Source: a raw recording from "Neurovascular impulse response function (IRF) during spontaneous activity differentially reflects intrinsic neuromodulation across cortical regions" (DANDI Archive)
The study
The authors image the dorsal cortex of awake, head-fixed mice by wide-field microscopy, recording neuronal calcium, a neuromodulator (norepinephrine or acetylcholine) and hemoglobin together, to study how neuronal activity relates to blood signals across arousal states and cortical regions.

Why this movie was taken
It is one of many resting recordings, not chosen for its content. Female Thy1-jRGECO1a mouse, no stimulus. One hemisphere, front up, midline at right, shown in four simultaneous panels, left to right: calcium (jRGECO1a dF/F), acetylcholine (GRAB-ACh dF/F), total hemoglobin change (blood volume), deoxyhemoglobin change. Brighter means more; each panel has its own fixed scale. The clip lasts 37.4 s at about 0.2 s per frame (two 10 Hz frames averaged), excerpted from a longer run, in the half where pupil size varies most. Smoothed and masked; no motion or bleaching correction by the clip makers. Single cells are not resolved; scale not recorded. Vessel outlines or dimming in panels 1-2 can be artefacts. Whisking was above its usual level at about 1.5-9 s and 25.5-37 s; pupil diameter was near 0.79 of eye diameter, then 0.82-0.87 from about 28.5 s.

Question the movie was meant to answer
How do calcium, acetylcholine and hemoglobin vary over time and across the cortex, and do their changes relate to each other or to whisking and pupil size?

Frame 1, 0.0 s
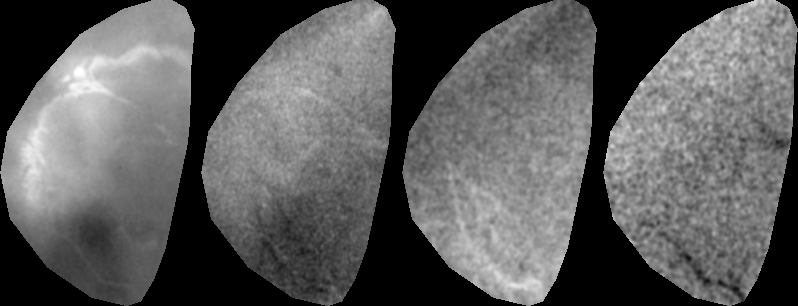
The dorsal cortex of this awake mouse couples three players: excitatory neurons, mostly pyramidal cells, whose Thy1-driven jRGECO1a reports calcium entry during spiking; cholinergic axons from the basal forebrain, whose released acetylcholine is read by GRAB-ACh; and the vessels that feed them. In other work, active neurons dilate arterioles within about a second or two, so blood volume rises and fresh oxygenated blood washes out deoxyhemoglobin, while acetylcholine rises with arousal and movement. The recording asks how tightly these follow one another when whisking and pupil size vary without a stimulus.

At the start the mouse is already fairly aroused, with a wide pupil (about 0.79), just before the stronger whisking begins. The cortex is not uniform: calcium is high in lateral and anterolateral, probably somatosensory, cortex and in a frontal, probably motor, strip, and lowest in a posterior patch, probably in or near visual cortex. The sharp arc and strip do not lie over visible vessels, except at the arc's thin medial end, so most of that pattern is probably neuronal. Acetylcholine is also lower posteriorly, whereas blood volume is higher there and a posterior vessel is low in deoxyhemoglobin, which fits well-oxygenated blood filling it. That mismatch could be a delayed response to earlier activity, or hemoglobin absorbing some of the fluorescence; one frame cannot decide.

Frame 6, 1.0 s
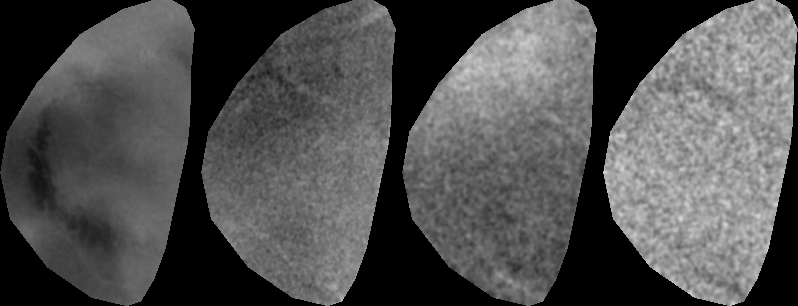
Excitatory neurons in lateral, probably somatosensory, cortex leave an active phase while frontal, probably motor, neurons keep firing a little longer. Lateral calcium falls within a few tenths of a second, and a band that was among the brightest areas becomes the darkest by 1.0 s. The posterior patch dips further at 0.2 s, then partly recovers. Frontal and anterolateral calcium stays high until about 0.6–0.8 s before it too drops, so the shutdown reaches the front last rather than lowering the whole cortex evenly. This precedes the stronger whisking, so it is probably spontaneous network activity.

Blood volume reorganises more slowly: it rises in frontal cortex, clearest from 0.8 s, while the posterior excess drains. The frontal rise fits arterioles responding to the anterior calcium, and the posterior fall fits the low activity there. Deoxyhemoglobin rises broadly from 0.2 s and the posterior vessel loses its contrast, consistent with less fresh blood washing through.

Acetylcholine recovers posteriorly and drops frontally, roughly mirroring blood volume. Release may truly have shifted, but hemoglobin absorbing sensor light could contribute.

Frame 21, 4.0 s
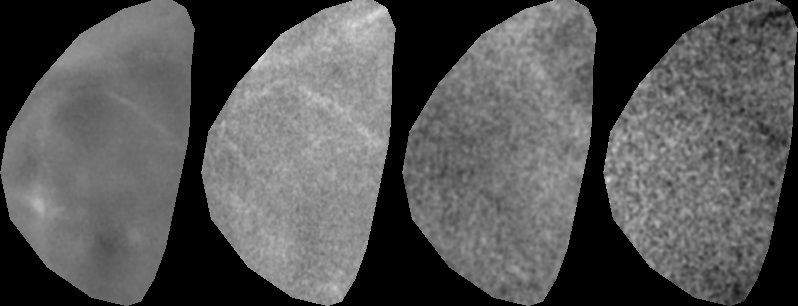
Excitatory neurons first fall silent across most of the hemisphere at 1.2 s, then those in anterolateral, probably somatosensory, cortex and an adjoining frontal, probably motor, strip fire a brief burst at 1.6 s, as stronger whisking begins. By 2.0 s only the frontal part persists. Movement commands and sensory feedback could both contribute. A second calcium rise peaks at 2.8 s in medial and posterior cortex while the anterolateral band is quiet, so activity shifts between networks. By 4.0 s it has subsided, leaving a small posterolateral focus.

The vessels respond later. Posterior blood volume stays low until about 3.0 s, then recovers as the frontal excess fades. Deoxyhemoglobin climbs posteriorly to about 2.0–2.4 s, then falls across the cortex by 4.0 s. Since volume does not rise everywhere, faster inflow of oxygenated blood probably contributes, plausibly driven by both bursts.

Acetylcholine dips with the silence at 1.2 s and becomes higher and more even by 4.0 s, consistent with broad cholinergic release during whisking. Its posterior rise despite recovering blood volume weakens the idea that absorption alone explains this signal, though frontal clearing may exaggerate the rise there.

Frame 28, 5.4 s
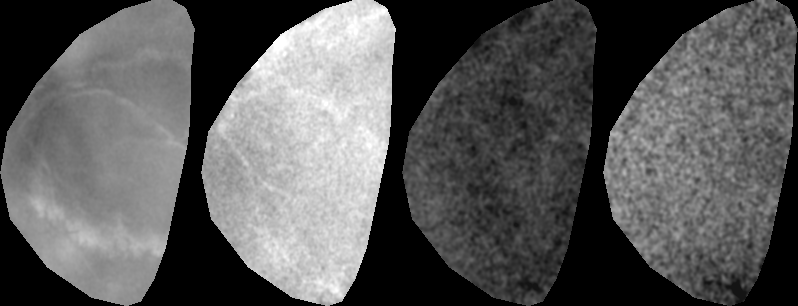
Acetylcholine surges across the hemisphere while the vessels lose blood volume, so in this whisking bout the cortex is not simply filling in response to local firing. Volume drops almost everywhere together between 4.2 and 4.4 s, most steeply in frontal and medial cortex, and keeps falling to 5.4 s. Deoxyhemoglobin does not follow it: it recovers slightly to 4.6 s, dips again to 5.2 s, and ends about where it began, so mainly oxygenated blood is being lost. Arteriolar constriction fits that better than venous drainage. Arousal-linked norepinephrine, which constricts arterioles in other work, is a plausible but unmeasured cause.

Acetylcholine climbs mostly after 4.6 s, in steps at 4.8 and 5.2–5.4 s, and strongest frontally. Reduced hemoglobin absorption could inflate it, but the first and steepest loss of volume, to 4.4 s, brought no rise, so release probably contributes.

Excitatory neurons recruit a new network: the posterolateral calcium focus extends into a band reaching the midline by 5.2–5.4 s, probably posterior parietal or anterior visual cortex, replacing the quiet posterior patch.

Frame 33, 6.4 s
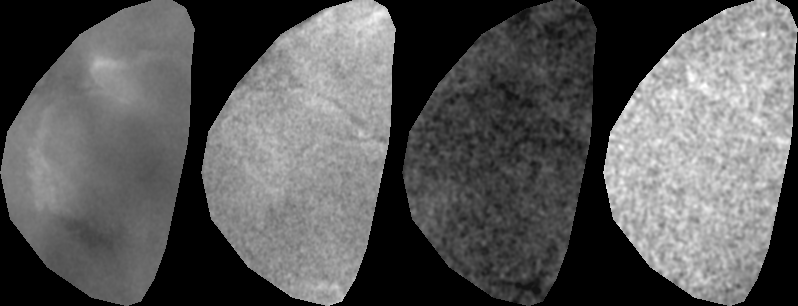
The acetylcholine surge peaks together with a brief hemisphere-wide rise in neuronal calcium and is already ending, while the cortex pays for the earlier vessel constriction with lower oxygenation. Both signals peak at 5.6 s, acetylcholine most in medial and frontal cortex and least laterally, and acetylcholine then falls steadily to 6.4 s. It is already dropping at 5.8 s while blood volume sinks to its lowest, especially medially and frontally. Reduced hemoglobin absorption would push the sensor the other way, and the roughly 3% calcium rise is too small for optical crosstalk, 3–9% with a similar sensor pair (PMC11177117), to explain a signal gain of more than 2%. This supports a brief, real pulse of release followed by clearance.

Deoxyhemoglobin climbs across the hemisphere from about 5.4–5.6 s, over a second after volume began falling. With volume still low, oxygenated blood must be scarce; slower inflow while neurons keep consuming oxygen is the likely reason. Volume recovers slightly by 6.4 s.

Excitatory neurons switch networks as acetylcholine declines. The posterior calcium band, strongest at its lateral end at 5.8 s, collapses, leaving a quiet posterolateral patch. Activity shifts forward into lateral, probably somatosensory, cortex, and a frontal, probably motor, focus grows from 6.2 s.

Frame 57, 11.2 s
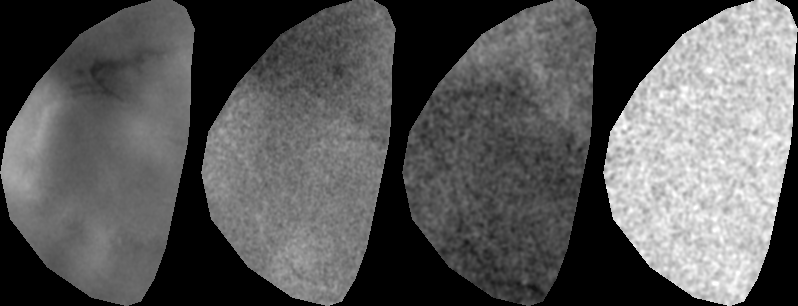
Excitatory neurons move from sustained local activity to large, alternating swings as the stronger whisking ends near 9 s. The frontal and posterolateral calcium foci persist until 8.0 s. An arc along the anterolateral, probably somatosensory, cortex is active at 8.8 s but deeply quiet by 9.2–9.6 s, when most of the hemisphere also quiets. A posterolateral, possibly barrel-cortex, burst and a frontal focus follow at 10.4 s, and by 11.2 s the frontal area is silent while the lateral rim is active. Falling acetylcholine may permit this more synchronised activity, as lower arousal does in other work.

Acetylcholine declines mainly in frontal cortex, where rising blood volume could also absorb sensor light; posteriorly it holds near 1–1.5% until about 10.8 s while volume there is low. Its brief posterolateral rise at 10.4 s matches the calcium burst, so local release or signal crosstalk is possible.

The vessels recover only briefly: volume partly recovers and deoxyhemoglobin falls to 8.4–8.6 s, then deoxyhemoglobin climbs as central and posterior volume drops again. Frontal cortex refills by 11.2 s, plausibly after its repeated firing, yet deoxyhemoglobin stays high there, so washout has not followed.

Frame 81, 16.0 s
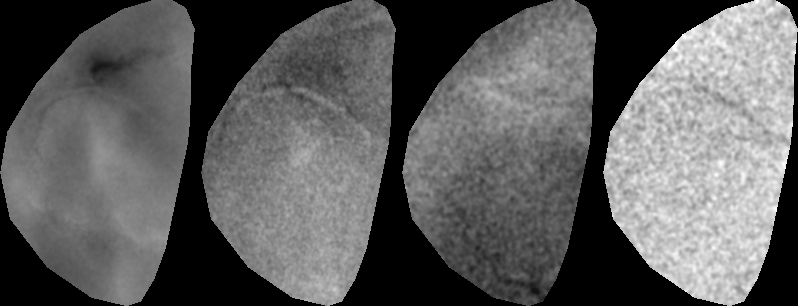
Excitatory neurons now fire in large, patchy, alternating bursts while whisking is low, and the vessels track them more closely than during the whisking bout. Frontal, probably motor, and barrel-like lateral cortex activate together at 12.0 s; by 12.8 s only the lateral patch remains. Both are active again at 13.6 s, now with posterior, probably visual, cortex. The strongest burst fills the far lateral rim at 14.2–14.4 s while that posterior patch falls silent, and by 16.0 s a frontal focus is deeply quiet.

Frontal blood volume jumps by 12.4 s and peaks at 13.0 s, about a second after the frontal burst. Lateral volume rises steeply by 14.8 s and plateaus near 15.2 s, also about a second after its burst, as expected if arterioles dilate in response. Deoxyhemoglobin dips broadly to 13.2 s, so the washout missing at 11.2 s did follow, but it rebounds by 14.4–14.6 s as volume falls.

Acetylcholine no longer simply declines: it dips at 12.8 and 15.2 s and peaks at 13.6 s. These swings partly mirror blood volume, so hemoglobin absorption probably contributes, though real fluctuating release remains possible.

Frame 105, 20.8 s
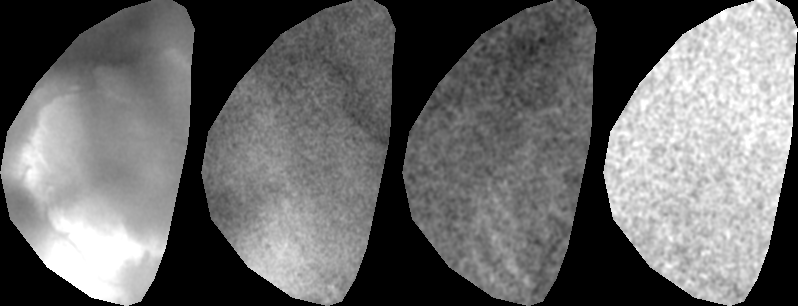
Excitatory neurons fall silent along the anterior cortex, then posterior cortex fires the strongest calcium burst so far, without increased whisking. Lateral and central cortex are active at 16.8 s while a posterior patch is quiet. This reverses as posterolateral cortex fires repeatedly, at 18.0 and again near 19 s, while most of the hemisphere drops into brief silences at 17.8, 18.4 and 19.6 s that are deepest in a frontal, probably motor, strip and the anterolateral arc. Activity shifts toward medial cortex at 20.0 s, outlines central cortex at 20.2 s, then floods posterior, probably visual, cortex and the lateral rim from 20.6 s. Recurrent excitation probably synchronises these populations.

The vessels broadly follow: blood volume rises across the hemisphere to 18.0 s and deoxyhemoglobin dips at 18.2–18.4 s, plausibly washout after the bursts near 17 s. Frontal volume then falls, and is low by 18.8 s, after frontal silencing, while posterior cortex retains more blood. Deoxyhemoglobin rises again by 20.8 s, too early to show the vessels' response to the new burst.

Acetylcholine signal falls to 17.8 s, recovers, falls again to 19.6 s and peaks at 20.2 s, so it now swings with calcium. Posterior volume is not especially low at 20.8 s, so absorption alone explains the posterior rise poorly; local release or crosstalk is possible.

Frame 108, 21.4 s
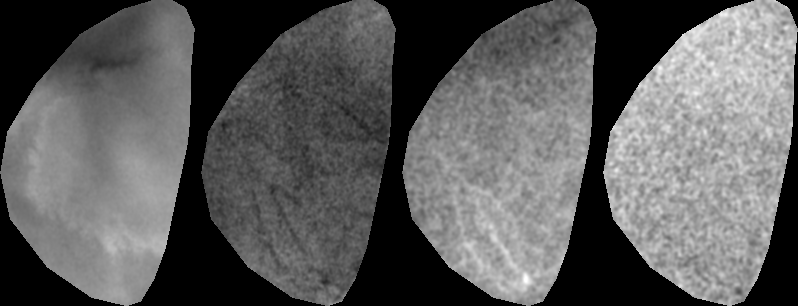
The posterior burst ends almost as abruptly as it grew, and the vessels now answer it. Excitatory neurons in posterior cortex hold near their maximum to 21.0 s while the lateral rim begins to dim, then stop firing together: calcium shrinks to a small focus at 21.2 s, and is nearly even by 21.4 s. Adaptation and recurrent inhibition probably end such bursts. Frontal, probably motor, neurons stay quiet, most deeply in a narrow strip.

Blood volume climbs from 21.0 s everywhere except that quiet frontal region, most sharply in branching posterior vessels, as expected if arterioles dilate where neurons just fired. Deoxyhemoglobin stays high until 21.2 s, then falls, more posteriorly than frontally, so washout follows filling by a few tenths of a second.

The acetylcholine signal stays high posteriorly to 21.0 s, as calcium does, then drops. By 21.4 s it carries dark vessel outlines and survives best in blood-poor frontal cortex, so hemoglobin absorption probably exaggerates the fall, though clearance may contribute.

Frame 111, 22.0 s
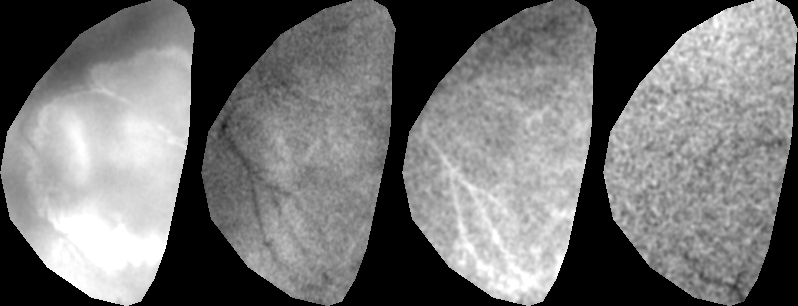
Excitatory neurons reignite only 1.2 s after the last posterior peak, so the pause at 21.4 s was a brief lull. Calcium rises first at 21.6 s in lateral, probably barrel, cortex, with a hot posterolateral focus and a weaker medial patch. By 21.8 s the activity forms an arc reaching the posterior midline, and by 22.0 s it floods posterior, probably visual, cortex while a lateral stripe stays active. This sequence suggests spread through linked areas, though staggered common input, perhaps thalamic, could look the same. Anterolateral frontal cortex remains quiet.

The vessels are still answering the 20.8 s burst: posterior and lateral branches fill further, and deoxyhemoglobin falls most in central and posterior cortex, leaving a depleted posterior vessel by 22.0 s. Fresh inflow is therefore outpacing oxygen use.

Acetylcholine signal rises centrally at 21.6 s and more widely by 22.0 s despite increasing blood volume. Absorption should lower it, as the dark vessel outlines show, so local release or calcium-sensor crosstalk is more likely.

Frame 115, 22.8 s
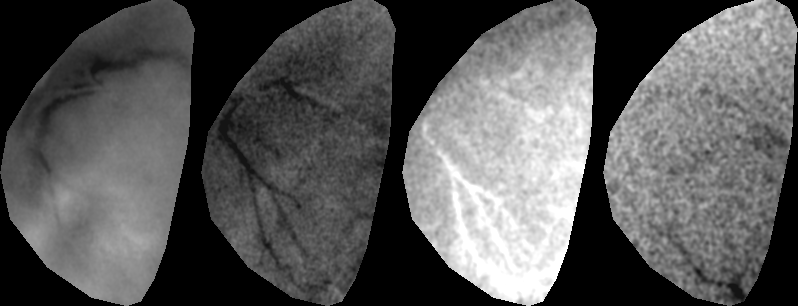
The vessels now deliver their largest response yet, just as the excitatory neurons that probably drove it go quiet. Blood volume keeps climbing after the burst and jumps by 22.8 s in posterior and medial cortex, about 0.8 s after the second calcium peak, so dilation from the two bursts probably adds up. Deoxyhemoglobin falls further, now frontally too, and the posterior vessel is strongly depleted: oxygen supply outruns use.

Posterior calcium shrinks at 22.2 s, collapses by 22.4 s, rebounds strongly for one moment along the lateral rim and a posterior band at 22.6 s, then fades. Repeated recruitment against recurrent inhibition or adaptation could produce this stuttering end. An anterior-to-anterolateral arc is deeply quiet by 22.8 s; except at its thin medial end it does not follow the filled vessels, so it probably marks neuronal silence.

The acetylcholine signal drops and partly rebounds with calcium at 22.4–22.6 s while blood volume changes little. Optical crosstalk, 3–9% with a similar sensor pair (PMC11177117), would explain only about a third of the 1.9% drop that accompanies a 6.5% calcium fall. A shared artefact or rapid release that follows local firing must also contribute.

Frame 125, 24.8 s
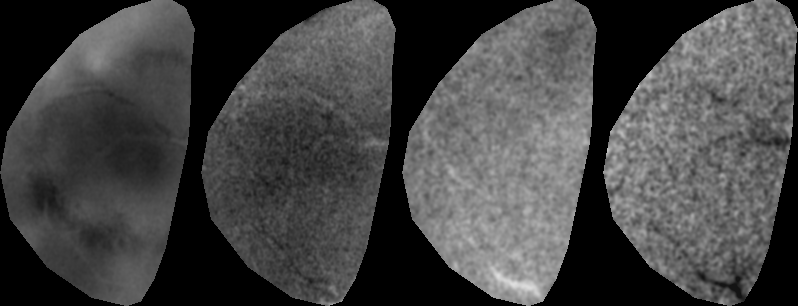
Excitatory neurons fall briefly silent over most of the hemisphere at 23.0 s, then lateral, probably barrel, cortex fires a strong burst at 23.2 s while a posterior patch stays dim. By 23.4 s the activity has moved to a posterolateral and posteromedial band, which suggests a travelling wave, and it fades by 23.8 s. The lateral band then falls deeply silent at 24.2–24.4 s, probably a synchronised off-period after firing. By 24.8 s silence occupies posterolateral and central-medial patches instead. A small frontal, probably motor, focus is active from 23.8 s.

The vessels pass their peak. Blood volume tops out at 23.0 s and deoxyhemoglobin bottoms at 23.2–23.4 s, with oxygen-rich blood marking posterior and medial vessels. Volume then drains and deoxyhemoglobin rebounds to 24.0–24.2 s. A small shoulder in volume at 24.2–24.6 s and a second clear fall in deoxyhemoglobin, to 24.8 s, come about a second or more after the 23.2–23.4 s firing, as a weaker local response would; volume then drops sharply by 24.8 s.

The acetylcholine signal bottoms with calcium at 23.0 s, rises with the lateral burst, and falls sharply in lateral and central cortex at 24.0–24.2 s while volume hardly changes, so absorption cannot explain that fall. It keeps following calcium, but by more than the small optical crosstalk reported for a similar sensor pair (PMC11177117), so linked release or a shared artefact is possible.

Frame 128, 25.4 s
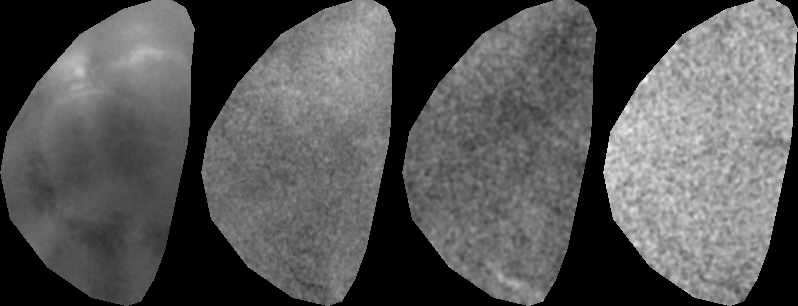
The anterior cortex wakes just before stronger whisking returns at about 25.5 s, while the vessels give up the last of the earlier oxygen surplus. Excitatory neurons in anterolateral, probably face or whisker somatosensory, cortex fire a brief burst at 25.0 s that fades along the rim by 25.4 s. A frontal, probably motor, strip and an adjoining focus stay active, while posterior cortex remains quiet. This could be movement preparation or early whisking; the strip does not lie over a visible vessel, so a vascular outline is unlikely.

Blood volume drains throughout, most deeply in frontal-medial and central cortex, and deoxyhemoglobin climbs steeply by 25.2 s, erasing the oxygen-rich vessels. Losing volume while deoxyhemoglobin rises means oxygenated blood is falling. Fading hyperemia probably explains part of this; arousal-linked constriction could add to it.

Acetylcholine signal rises across the hemisphere, strongest frontally by 25.2–25.4 s, where volume is lowest. Renewed release is plausible as whisking nears, but reduced absorption probably inflates it.

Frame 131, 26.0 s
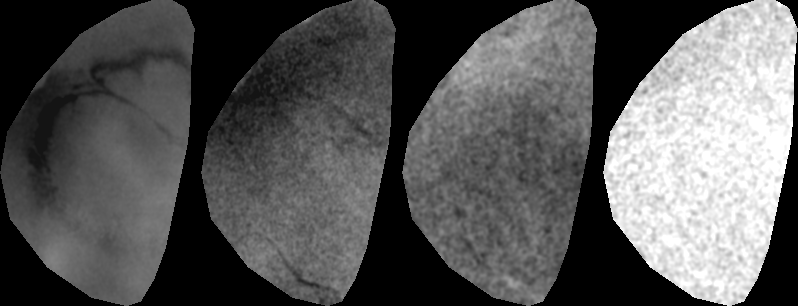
Excitatory neurons in the anterior cortex switch abruptly from firing to silence just as stronger whisking begins. Frontal, probably motor, calcium fades at 25.6 s. The anterolateral, probably face or whisker somatosensory, arc falls deeply quiet by 25.8 s, and the frontal strip follows by 26.0 s, while posterior activity recovers slightly. Recurrent inhibition after the 25.0 s burst could explain this. Movement artefact remains possible, but apart from the arc's thin medial end the silent band does not follow visible vessels.

Anterolateral and frontal blood volume rises from 25.8 s, about 0.8 s after that burst, as a local arteriole response would. Central and medial cortex remain blood-poor. Deoxyhemoglobin nevertheless climbs steeply everywhere, so fresh inflow has not outpaced oxygen use; a widespread slowing of flow, possibly arousal-linked constriction, is plausible.

Acetylcholine signal collapses where the anterior cortex refills, and a posterior vessel outline darkens, so absorption probably contributes. The renewed release suggested at 25.4 s is therefore not sustained as whisking starts.

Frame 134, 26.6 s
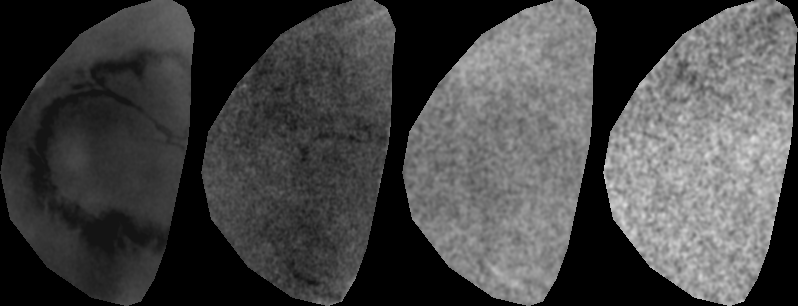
The vessels reopen across the hemisphere while excitatory neurons fall quieter, so blood supply and local firing move in opposite directions as whisking continues. Blood volume spreads from the refilled anterior cortex into central, medial and posterior cortex, peaks at 26.4 s and becomes nearly even by 26.6 s as the front begins to drain. Deoxyhemoglobin drops steeply from 26.2 s, most in frontal and anterolateral cortex, where refilling began. Washout therefore did follow, a few tenths of a second late, which weakens the sustained constriction suggested at 26.0 s. Posterior cortex had no strong recent burst, so a shared dilating signal probably adds to the response to anterior firing.

Neuronal silence extends from the anterolateral arc along lateral cortex into a posterior band by 26.4–26.6 s, around a less quiet central patch. Spreading recurrent inhibition or withdrawn common input could produce this, and most of the band does not follow visible vessels.

Acetylcholine signal bottoms anterolaterally at 26.2 s, then partly recovers while blood volume is still high, which absorption explains poorly. Its central and posterior fall accompanies refilling, so absorption may contribute there.

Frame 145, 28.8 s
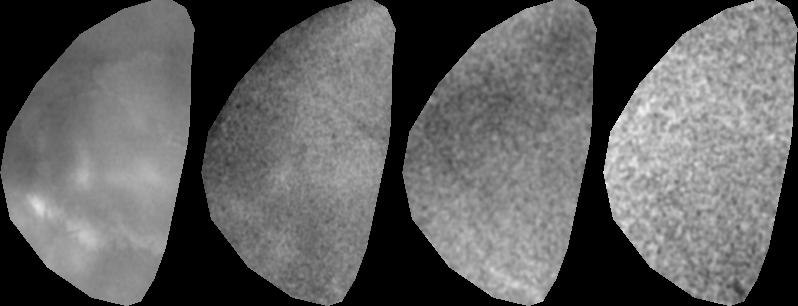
Excitatory neurons emerge from their silence in two steps, while the vessels' reopening proves brief. Calcium recovers broadly by 27.0 s with a short frontal burst, but the anterolateral arc stays quiet until it fades at 28.4–28.8 s. A posterolateral focus then ignites at 28.4 s as pupil widening approaches, joined by a second focus behind it and central-medial activity by 28.6 s. Rising arousal or whisker feedback could release these linked areas together.

Blood volume drops by 27.0 s and is lowest centrally near 27.4 s, while deoxyhemoglobin climbs to a peak at 27.8 s: oxygenated blood is lost again, perhaps through renewed constriction or slow vessel oscillation. Posterior cortex refills from 28.0 s, before the new foci appear, so they cannot have started it. Deoxyhemoglobin begins to fall at the same time and, apart from a momentary jump at 28.4 s, is lower by 28.6–28.8 s, most posteriorly, consistent with washout.

Acetylcholine signal recovers by 27.0 s, plunges anterolaterally at 28.4 s, then rebounds mainly medially. The plunge lasts a single time point and coincides with that equally brief deoxyhemoglobin jump, too fast for oxygenation to change, so a movement artefact is likelier than a drop in release.

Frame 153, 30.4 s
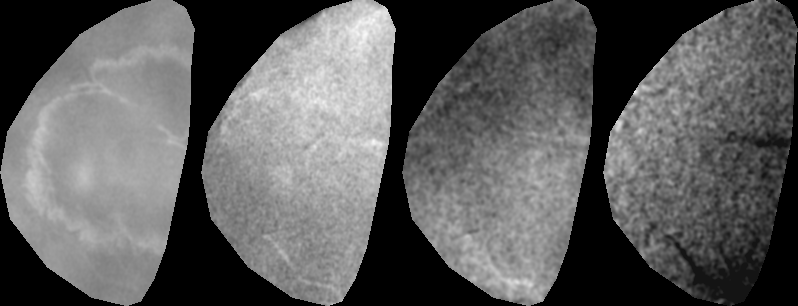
Excitatory neurons hand activity from the posterolateral foci to a ring around central, probably somatosensory, cortex, and calcium stays above baseline over most of the hemisphere without the earlier deep silences. The foci fade from 29.4 s; the anterolateral arc and frontal strip switch on by 29.6 s, and the arc lengthens backward along the lateral rim, nearly closing by 30.4 s. It stays in place rather than expanding, so an outward-travelling wave is unlikely. This same arc was silent earlier, so rebound from inhibition or shared arousal input is plausible; steadier, more depolarised activity with arousal is known in excitatory cortical neurons (PMC6063730). Most of it does not match the oxygen-rich vessels, weakening a purely vascular explanation, though its thin medial end does follow one.

Posterior and central blood volume peaks at 29.8 s, about a second after the foci were strongest, and deoxyhemoglobin plunges, most posteriorly: washout. Volume then drains, especially frontally, yet deoxyhemoglobin dips again at 30.4 s after a momentary rebound, so blood remains well oxygenated.

Acetylcholine signal is low at 29.0 s, climbs from about 30.0 s and jumps frontally at 30.4 s. Frontal volume falls over that same half second, so reduced absorption could account for much of the rise; added release with the wider pupil is plausible, as sustained dilation accompanies cholinergic activity in other work (PMC5105162).

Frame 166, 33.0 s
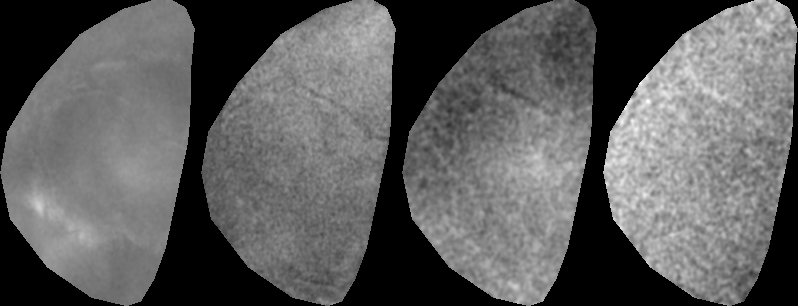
Excitatory neurons shift from the ring to a central burst, and blood later collects where that burst occurred. The ring weakens by 30.8 s. Calcium then surges in central-medial cortex from 31.0–31.2 s and peaks at 31.6 s with a second, more lateral focus and a strong posterior band, perhaps linked somatosensory and parietal areas driven by whisker feedback. It collapses by 32.2 s; a posterolateral focus ignites at 32.6 s and outlasts the fading ring.

Central-medial blood volume climbs from about 31.6 s, roughly 0.6 s after the surge begins, stands out by 32.0 s and strengthens by 33.0 s. That is a local match expected if arterioles dilate after firing, while frontal and anterolateral cortex stay blood-poor. Deoxyhemoglobin nevertheless climbs steeply to 31.2 s, ending the washout, and more slowly to 32.6 s, most laterally. Only modest medial relief follows, so inflow barely outpaces oxygen use.

Acetylcholine signal shifts from frontal to central-medial cortex, then falls widely after 31.6 s. Frontal volume remains low, so clearance is plausible there; the small sensor spot matching the lateral calcium focus could be local release or crosstalk.

